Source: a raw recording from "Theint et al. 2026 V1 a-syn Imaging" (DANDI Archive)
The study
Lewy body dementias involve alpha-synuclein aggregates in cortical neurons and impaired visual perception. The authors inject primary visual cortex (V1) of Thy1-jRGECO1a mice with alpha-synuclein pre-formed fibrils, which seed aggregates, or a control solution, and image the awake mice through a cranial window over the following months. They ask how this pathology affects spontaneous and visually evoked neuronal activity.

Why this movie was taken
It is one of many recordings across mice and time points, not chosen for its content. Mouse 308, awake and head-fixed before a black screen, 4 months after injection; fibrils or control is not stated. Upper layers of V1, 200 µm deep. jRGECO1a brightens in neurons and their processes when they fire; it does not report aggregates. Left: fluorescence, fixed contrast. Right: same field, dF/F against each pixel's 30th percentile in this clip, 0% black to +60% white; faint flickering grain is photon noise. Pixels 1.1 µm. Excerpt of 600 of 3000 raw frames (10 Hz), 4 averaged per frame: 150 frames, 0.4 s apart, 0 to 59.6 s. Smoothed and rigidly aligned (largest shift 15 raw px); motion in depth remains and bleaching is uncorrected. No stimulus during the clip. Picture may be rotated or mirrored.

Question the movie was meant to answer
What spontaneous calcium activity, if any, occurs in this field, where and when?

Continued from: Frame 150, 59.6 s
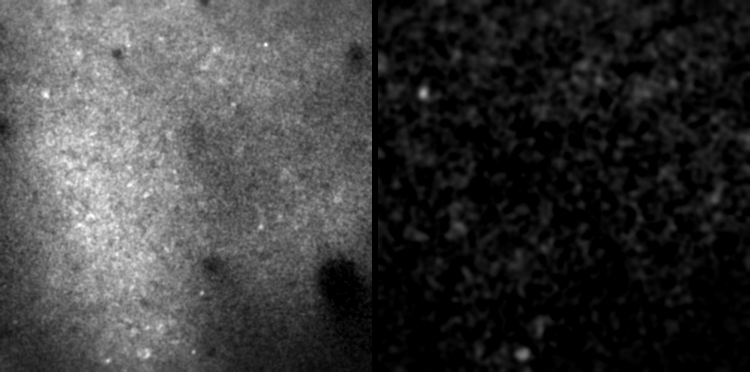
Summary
In layer 2/3, spikes admit calcium that brightens jRGECO1a, and in Thy1-jRGECO1a visual cortex the signal halves in about 0.15 s (PMC6181368). Here the neuropil forms a bright haze, from which scattered somata emerge. From 0 to 20 s single cells or small groups fired briefly, several of them repeatedly at fixed places. From 22.4 to 25.2 s the neuropil rose up to 23% and about thirty somata were bright at once, then nearly all fell together at 25.6 s. A neuron near the lower edge fired from 23.6 to about 34 s in a fluctuating train. Sparse single-cell firing continued to 49.2 s, a second, smaller raised state followed from 49.6 to 50.4 s with rapid turnover to 52 s, and activity was sparse again to the end.

The tissue moved in depth mainly at 4.0 to 5.2, 22 to 25 and 49.6 to 52.4 s, when fine puncta lost contrast. Outside these periods they were nearly steady, so most brief flares there are probably real firing.

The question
Yes: the movie shows sparse, staggered spontaneous firing in scattered somata, about two bright sites in a typical steady frame. The best examples are a neuron in the brightest neuropil, bright at 3.6 s, 13.6 to 14.8 s and about 17 s; the long train of the lower-edge neuron; two close neighbours with opposite courses at 33.2 to 33.6 s; and the soma beside the upper small vessel, bursting at 33 s, 38 s, 45 to 47.6 s and 51.6 s. The episode at 22.4 to 25.2 s is the strongest candidate for a population event: many cells stay bright at 25.2 s, when puncta have regained over 90% of their contrast. It is not secure, because it began with movement and most of its cells were not seen active in steady frames. Quiet frames cannot exclude firing outside the plane. Nothing here can be attributed to fibrils, since treatment is unstated.

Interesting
One soma is a dim ring during most of the first 20 s, switches on at 23.6 s and stays intermittently raised to about 50 s. Since the indicator clears quickly, this probably means irregular spiking sustained for tens of seconds, perhaps in a tonically driven or stressed cell. Confidence is moderate, because nearby puncta stay sharp but slow drift is not excluded. Volumetric imaging with a calcium-independent fluorophore, or a cell-attached recording, would test it.

Many fine puncta recur at fixed places, and their contrast follows focus. Indicator in lysosomes is likely, since jRGECO1a puncta contain LAMP-1 in other work (PMC4846379), but boutons or swollen neurites are possible. Post-mortem staining for LAMP-1, axonal markers and phosphorylated alpha-synuclein in the same field would help.

Both raised states coincide with tissue displacement, and the first is followed by a dip of about 8% below baseline at 26.0 to 26.4 s. Movement or arousal might drive displacement and real activity together, and the dip could be reduced drive or more blood absorbing light. The large vessel's outline area does not change measurably. I am confident of displacement, but not of the links. Recording running, pupil size, labelled plasma and several depths simultaneously would test them.

